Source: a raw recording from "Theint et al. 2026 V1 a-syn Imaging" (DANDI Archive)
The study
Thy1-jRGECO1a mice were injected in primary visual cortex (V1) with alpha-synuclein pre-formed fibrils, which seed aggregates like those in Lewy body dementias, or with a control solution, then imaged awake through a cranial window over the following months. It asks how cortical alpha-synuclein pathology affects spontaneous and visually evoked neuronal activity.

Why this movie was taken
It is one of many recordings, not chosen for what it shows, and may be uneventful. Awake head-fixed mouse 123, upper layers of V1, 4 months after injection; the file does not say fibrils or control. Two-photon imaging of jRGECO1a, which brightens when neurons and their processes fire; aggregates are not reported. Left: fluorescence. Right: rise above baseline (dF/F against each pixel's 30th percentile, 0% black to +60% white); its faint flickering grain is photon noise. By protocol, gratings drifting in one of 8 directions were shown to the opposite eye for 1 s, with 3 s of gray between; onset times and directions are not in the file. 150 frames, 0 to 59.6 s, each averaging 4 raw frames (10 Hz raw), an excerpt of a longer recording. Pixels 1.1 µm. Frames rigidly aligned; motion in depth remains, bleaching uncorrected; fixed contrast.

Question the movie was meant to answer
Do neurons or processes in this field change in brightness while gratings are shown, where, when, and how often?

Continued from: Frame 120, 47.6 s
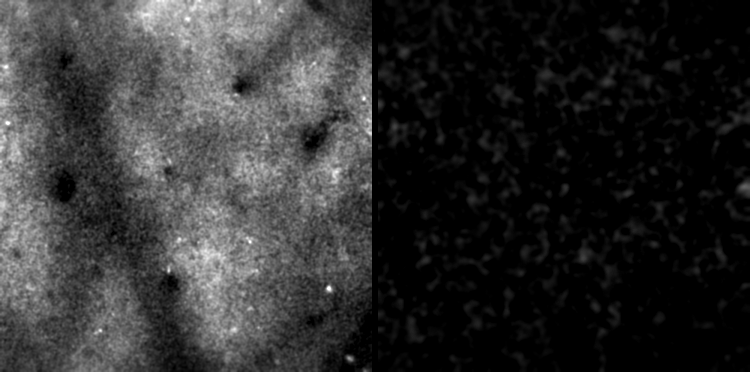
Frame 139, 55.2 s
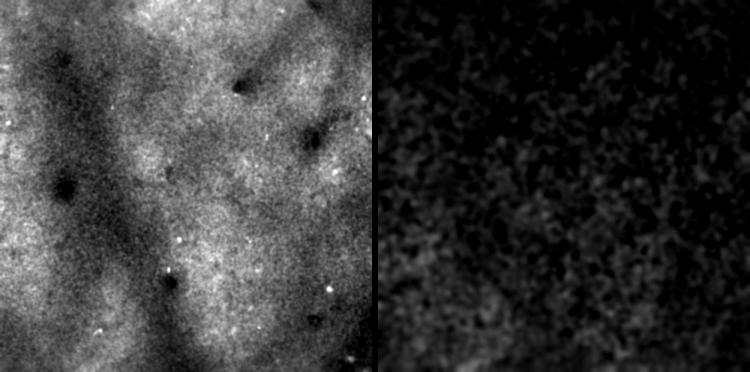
The ring-shaped neuron at the lower edge fired in two successive 4 s cycles, each time while the neuropil was low. It rises at 48.4 s, peaks at 48.8 s and fades by 50.0 s, then fires again at 52.8–53.2 s. After its 44.8 s burst, these keep the same point in the grating cycle, about 2 s after each neuropil peak, so the stimulus probably drives it, late rather than at onset.

Other cells fired once. The lower-left neuron is active at 48.0 s. The ring-shaped neuron in the upper left corner is weakly raised at 49.2–49.6 s and much brighter at 52.4–52.8 s, with a dark nucleus, and has mostly faded by 53.2 s. An irregular structure at the top edge, perhaps a cell body with short processes and the one that fired at 32.4 s, peaks at 54.0 s alongside a smaller lower-left site; both are silent now. Their little-changed surroundings favour local calcium entry.

The neuropil was broadly raised at 51.2 s, on the 4 s schedule, without any strong compact event. The later rise at 54.0 s follows the left flank of the dark band, as at 28.0 s, so a change in the vessel's shadow probably contributes. The rise due now is weak and mainly at the lower left, so the response varies between gratings.

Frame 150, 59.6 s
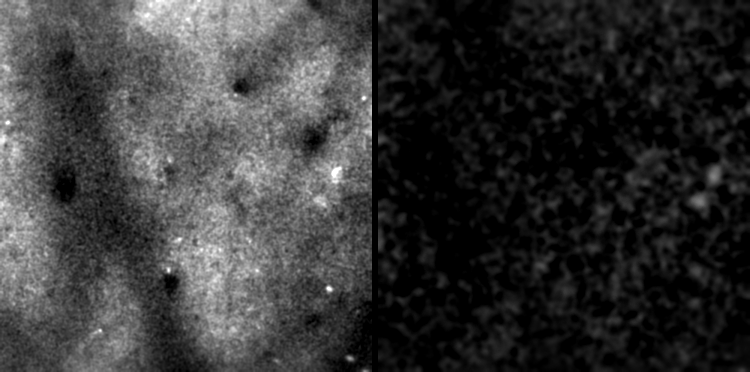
The ring-shaped neuron at the lower edge fired in a fourth successive grating cycle, at 56.4–56.8 s, after bursts near 44.8, 48.8 and 53 s. With those near 0.8, 4.8 and 20.4 s, every clear burst falls within the same 0.8 s of the 4 s cycle. This is strong evidence that the stimulus drives it, although it skipped the cycles between. Firing in four cycles in a row, if directions differ, implies broad tuning or a response not tied to direction. It fires about 2 s after the neuropil peak, so it may respond to the end of the grating or to the gray screen, or through feedback or the animal's reaction.

Other neurons fired in a staggered series while the neuropil stayed low. A small left-margin structure is active from 56.0 to 57.2 s, and the irregular structure at the top edge is active again at 56.8 s. The ring-shaped neuron in the upper left corner is raised at 57.2–57.6 s, with a dark nucleus, and weak by 58.0 s.

The neuropil rose broadly at 58.8–59.2 s, on schedule, then fell. The two neighbouring sites near the right edge that flashed together at 7.6 s are bright again now, at the same point of the cycle. Calcium entry is likely, but one lies on a standing point and a small depth shift could contribute.

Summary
Excitatory neurons in upper V1 load calcium when they spike, and jRGECO1a reports it in cell bodies and larger processes; the pooled neuropil mixes activity in many fine dendrites and axons. The two behaved differently. The neuropil rose across nearly the whole field every 4 s, for 0.4–0.8 s at a time, then fell to or below baseline. Compact events were sparse, usually one or two at a time for about 0.4–1.2 s, and most were scattered over the cycle. One ring-shaped neuron at the lower edge kept to the same 4 s cycle, firing near 0.8, 4.8, 20.4, 44.8, 48.8, 53 and 56.8 s. A separate structure about 30 µm from it fired at 23.2 s together with a lower-left neuron, which fired again at 31.2–32.0, 33.2, 37.6–38.0 and 48.0 s. Strong events came below the branching gap at 30.8 and 37.6 s, and a neuron lit up with its attached process at 39.2 s. The upper-left ring-shaped neuron fired near 1.2, 30.4, 52.6 and, more weakly, 57.6 s. No lasting change in activity was evident.

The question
Yes, although stimulus times are still needed for proof. The neuropil peaked at the same point of the 4 s protocol cycle in 14 of 15 cycles, on average 7–8% above the second before. Recordings with gratings from two other mice show the same locking; a second grating recording from this mouse shows it only weakly, and two spontaneous recordings, one from this mouse, do not show it. The rise scaled with local fluorescence, so it is not stray light from the screen. See 2.8, 7.2, 15.2, 22.8, 26.8, 30.8, 35.2, 42.8, 47.2 and 59.2 s. Local events numbered roughly 50 at about two dozen sites, depending on the threshold; many did not follow the cycle. Grating directions and treatment are unknown, so nothing here bears on synuclein pathology.

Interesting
1. The lower-edge neuron fired in 7 of 15 cycles, always within the same 0.8 s and about 2 s after the neuropil peak. It may respond to the end of the grating, or through feedback or the animal's reaction. Confidence is high for the locking, low for the cause. Align the full recording to stimulus times and add running and pupil records.

2. Some small sites joined every fourth wave: one in the upper right near 15.2, 31.2 and 47.2 s, one at the lower left margin near 10.8, 26.8 and 42.8 s. If the eight directions ran in a fixed order, the same orientation could return every 16 s, as for tuned processes. Confidence is low to moderate: only three repeats each, chosen afterwards, though activity across all sites also repeated better every four or eight cycles than expected by chance. Test with the stimulus list.

3. The falls after each wave look like movement, but the tissue shifted sideways by no more than about 0.3 µm, and the gaps and standing points changed little in step. Fast decay of this sensor in Thy1 mice (half-decay 110–180 ms; PMC6181368) and loss of shared input can explain them. Small depth movement or a blood-volume change remains possible. Confidence is moderate. A calcium-insensitive second label would separate these.

4. At 27.2–28.0 s, and weakly at 54.0 s, a raised zone travelled along the dark band's flank without any sideways shift. The overlying vessel may have narrowed or its blood content changed. Confidence is moderate for a shadow change, low for narrowing. Label the plasma.

